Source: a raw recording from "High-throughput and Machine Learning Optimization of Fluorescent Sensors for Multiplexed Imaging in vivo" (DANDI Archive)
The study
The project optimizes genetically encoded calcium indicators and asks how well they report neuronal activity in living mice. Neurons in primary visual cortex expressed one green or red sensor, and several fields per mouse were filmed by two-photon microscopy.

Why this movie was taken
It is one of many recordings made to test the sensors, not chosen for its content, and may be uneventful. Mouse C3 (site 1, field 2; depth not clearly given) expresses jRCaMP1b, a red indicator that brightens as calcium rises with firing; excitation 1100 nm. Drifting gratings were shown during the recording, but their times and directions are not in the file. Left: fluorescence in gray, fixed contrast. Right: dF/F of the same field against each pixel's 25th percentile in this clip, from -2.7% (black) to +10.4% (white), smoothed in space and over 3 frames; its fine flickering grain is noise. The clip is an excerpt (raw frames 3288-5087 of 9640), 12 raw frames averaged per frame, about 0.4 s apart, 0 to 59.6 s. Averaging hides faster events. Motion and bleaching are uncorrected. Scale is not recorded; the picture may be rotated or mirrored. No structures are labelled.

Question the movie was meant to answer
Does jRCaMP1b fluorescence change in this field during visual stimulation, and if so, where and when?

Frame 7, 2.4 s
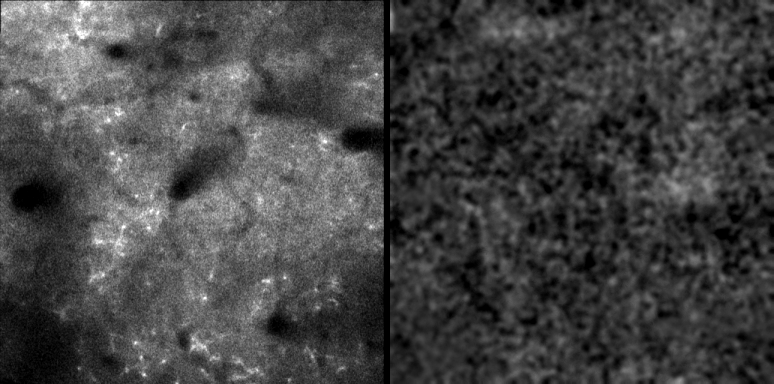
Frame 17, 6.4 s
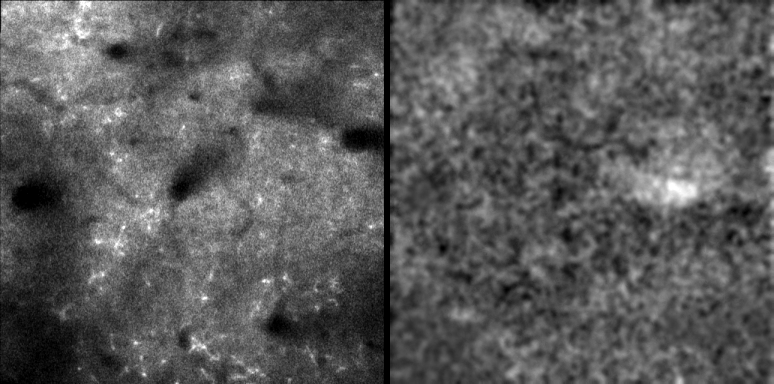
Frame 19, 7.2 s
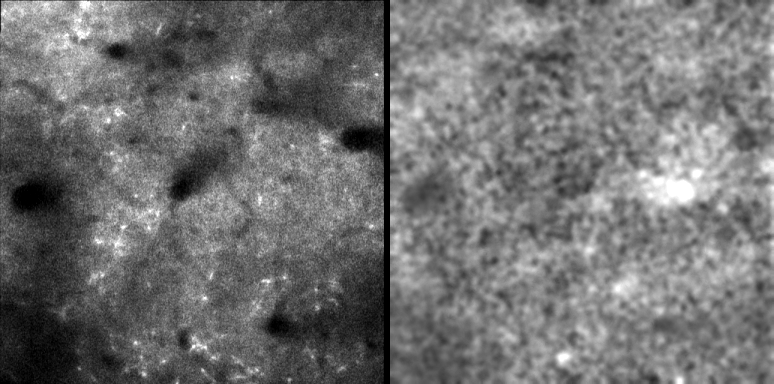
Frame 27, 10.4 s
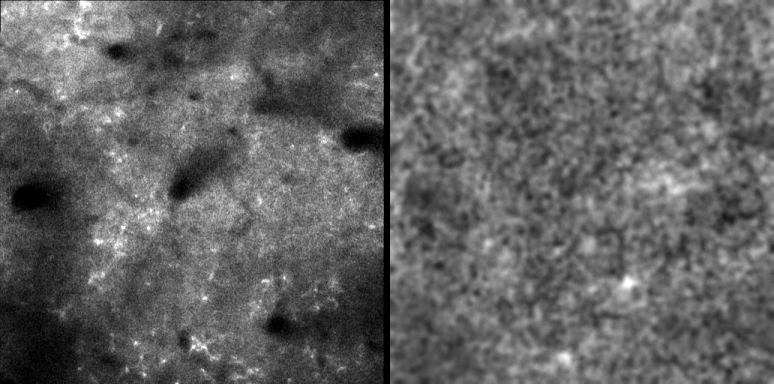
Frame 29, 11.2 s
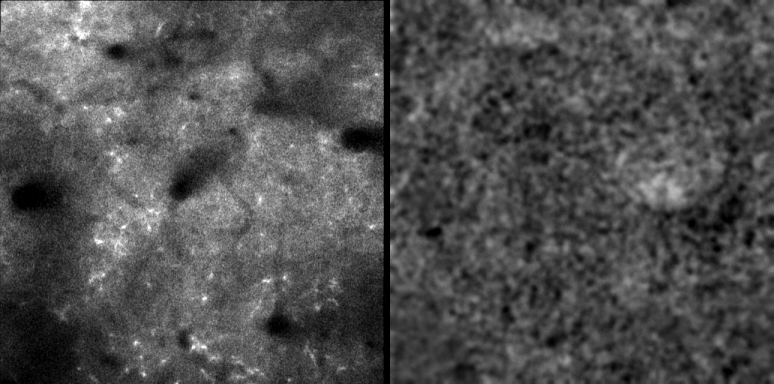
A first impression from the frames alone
A local neuropil territory builds up calcium mainly between the shared rises and is cut off after them. The patch brightens from about 2.4-3.2 s, climbs to a peak near 6.8-7.2 s, then loses most of its excess by 8.4 s. It builds again from 28.0 s, before the shared rise near 31 s. Weaker elevations in the same territory (11.2-13.6 s and 35.6-37.6 s) also fall in or near quiet phases. If the inferred 4 s grey, 4 s grating cycle is right, the neurites are most active in grey and lose drive soon after a grating starts. That is the opposite of the cell-sized sites. Possible causes are an off or rebound response, preference for a uniform screen, anticipation, or spontaneous activity that visual input interrupts. It is absent or weak in several grey periods, so it is not a fixed response.

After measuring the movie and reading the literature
A small cortex patch glows slowly, twice
In the visual cortex of a living mouse, one small patch without visible cell bodies brightened slowly in two of seven complete stimulus cycles, its bright spot shifting the same way each time, but this minute of film does not show that it prefers the grey screen or is switched off by moving stripes.

The tests that would settle this cannot be run: there is no stimulus log, no running or pupil record, and only about seven of forty trials. What follows concerns one field of one mouse.

A patch of cortex with no visible cell bodies, just below a large vessel shadow, brightens slowly twice. In the raw-intensity panel the bouts, 2.4-9.2 s and 28.0-33.2 s, are the largest local brightenings in the clip, peaking at 7.6% and 6.1% above the field. Whole-field motion stays within 0.1 px, focus is constant, and the neighbouring vessel does not follow it. Averaging twelve frames cannot make events of five to seven seconds.

The inferred cycle of grey and grating is put on better footing. The sensor's original paper used 4 s of each for 40 trials, and 9,640 frames over 40 trials is 241 each. With that clock, unfitted, the shared rise is steepest just after predicted grating onset in four of four movies of this mouse.

The claimed preference for grey does not hold up statistically. The patch is brighter in grey in five of seven complete cycles and dimmer in two, and 29% of arbitrary clock shifts give as large a difference. Nor is it consistently cut off. In the second bout some parts peak before the grating while others rise for over a second after it starts. In the first bout, however, the fall is nearly synchronous at 8.4-9.2 s, and this fits a cut-off. Both bouts build in grey. A stimulus effect is unproven, not excluded.

The bright spot also shifts leftward by about 40 px in both bouts. One test, of activation time against position, rejects a stationary patch both times. A second, of the centroid, rejects it only for the second bout (-10.3 px/s; implanted static patches reach -8.4). The first bout (-4.1 px/s) stays still through grey and shifts only after the grating. Overlapping sources ending at different times would do as well. The two tests disagree on speed, so I do not claim a travelling wave. The shift was noticed after looking.

The best account is spontaneous or state-related local neuropil activity against ordinary grating responses; cause and mechanism are untested. The nearest paper opened reports V1 neuropil fluctuating independently of the stimulus, but coherently over about 200 um. Hippocampal calcium microwaves look similar but were not found in V1. None of five other movies shows such a patch, though two are uninformative.

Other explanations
1. Off, grey-preferring or anticipatory neuropil truncated by gratings (about 20%): for, both clear bouts build in grey, and bout 1 changes abruptly after grating onset; against, absent or weak in the other 5 complete cycles, not significant, asynchronous fall in bout 2.
2. Direction-specific offset response (about 8%): would explain why few cycles show it; directions unavailable, untested. It is largest at the end of grey, unlike a simple offset transient.
3. Expression-related slow calcium wave (about 7%): slow and confined like hippocampal microwaves; but those were not seen in V1 or somatosensory cortex in more than 20 mice and typically began at 4 weeks, while this identifier says 21 days; travel here is firm in only one bout.
4. Vessel or oxygenation change, or very local tissue shift (about 7%): vessel correlations 0.13-0.14, whole-field shift within 0.1 px argue against; haemodynamic absorption was not measured.
5. One out-of-focus cell or dendritic tuft (about 3%): a single compact source should not shift about 40 px, though bout 1 alone could be overlapping sources that end at different times.

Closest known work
NEAREST: PMC5519560 (opened, passages): grating responses and stimulus-independent fluctuations of mouse V1 neuropil. Same: neuropil varies beyond the stimulus. Differs: its fluctuations are highly coherent over about 200 um with only a gentle decline; no slow confined patch in the passages read. Left as new: a confined slow bout, twice, with a shifting bright spot, and only as a case.
PMC4846379 (opened, passages): same sensor, area and excitation, probably same stimulus; its mice were anaesthetised; analyses somata and subtracts neuropil.
PMC11265795 (opened, passages): confined Ca2+ microwaves, 5-25 um/s, 200-300 um wide, with synapsin-AAV GCaMP or R-CaMP1.07. Same: slow and confined. Differs: hippocampus, neuronal somata, not seen in V1; speed cannot be compared because scale is unknown here.
PMC11782206 (opened, passages): injury-triggered wave in cortical neuropil; far larger and followed by depression.
PMC4632942 (abstract only): astrocyte microdomain events in V1, mostly spontaneous; different cell type.

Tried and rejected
Rigid motion and focus change; vessel lumen and shadow; bleaching (surround subtracted, linear trend removed); dF/F display scaling (patch seen in the raw left panel); choice of baseline, smoothing and surround (shift keeps its sign in 6 of 6 settings).
Processing: frames are 12-frame averages over 0.4 s and both bouts last 5-7 s, so averaging or projection would not make them; it hides faster events. There is no z-projection. The 25th-percentile baseline is fixed per pixel and cannot move a patch; quiet-period and median baselines agree. The one-minute excerpt is the serious limit: about 7 of 40 trials, so any grey preference may be chance or missed.
Withdrawn after checking: a travel speed of 30-35 px/s as a firm number, and travel as established in both bouts. The static cell-site controls for the centroid were too short to use (one gave +9.1 px/s from 4 points). Branching streaks in rec_16245580 not counted as a repeat: different shape, one window's local shift estimate reaches 0.45 px. One motion script failed and was redone.

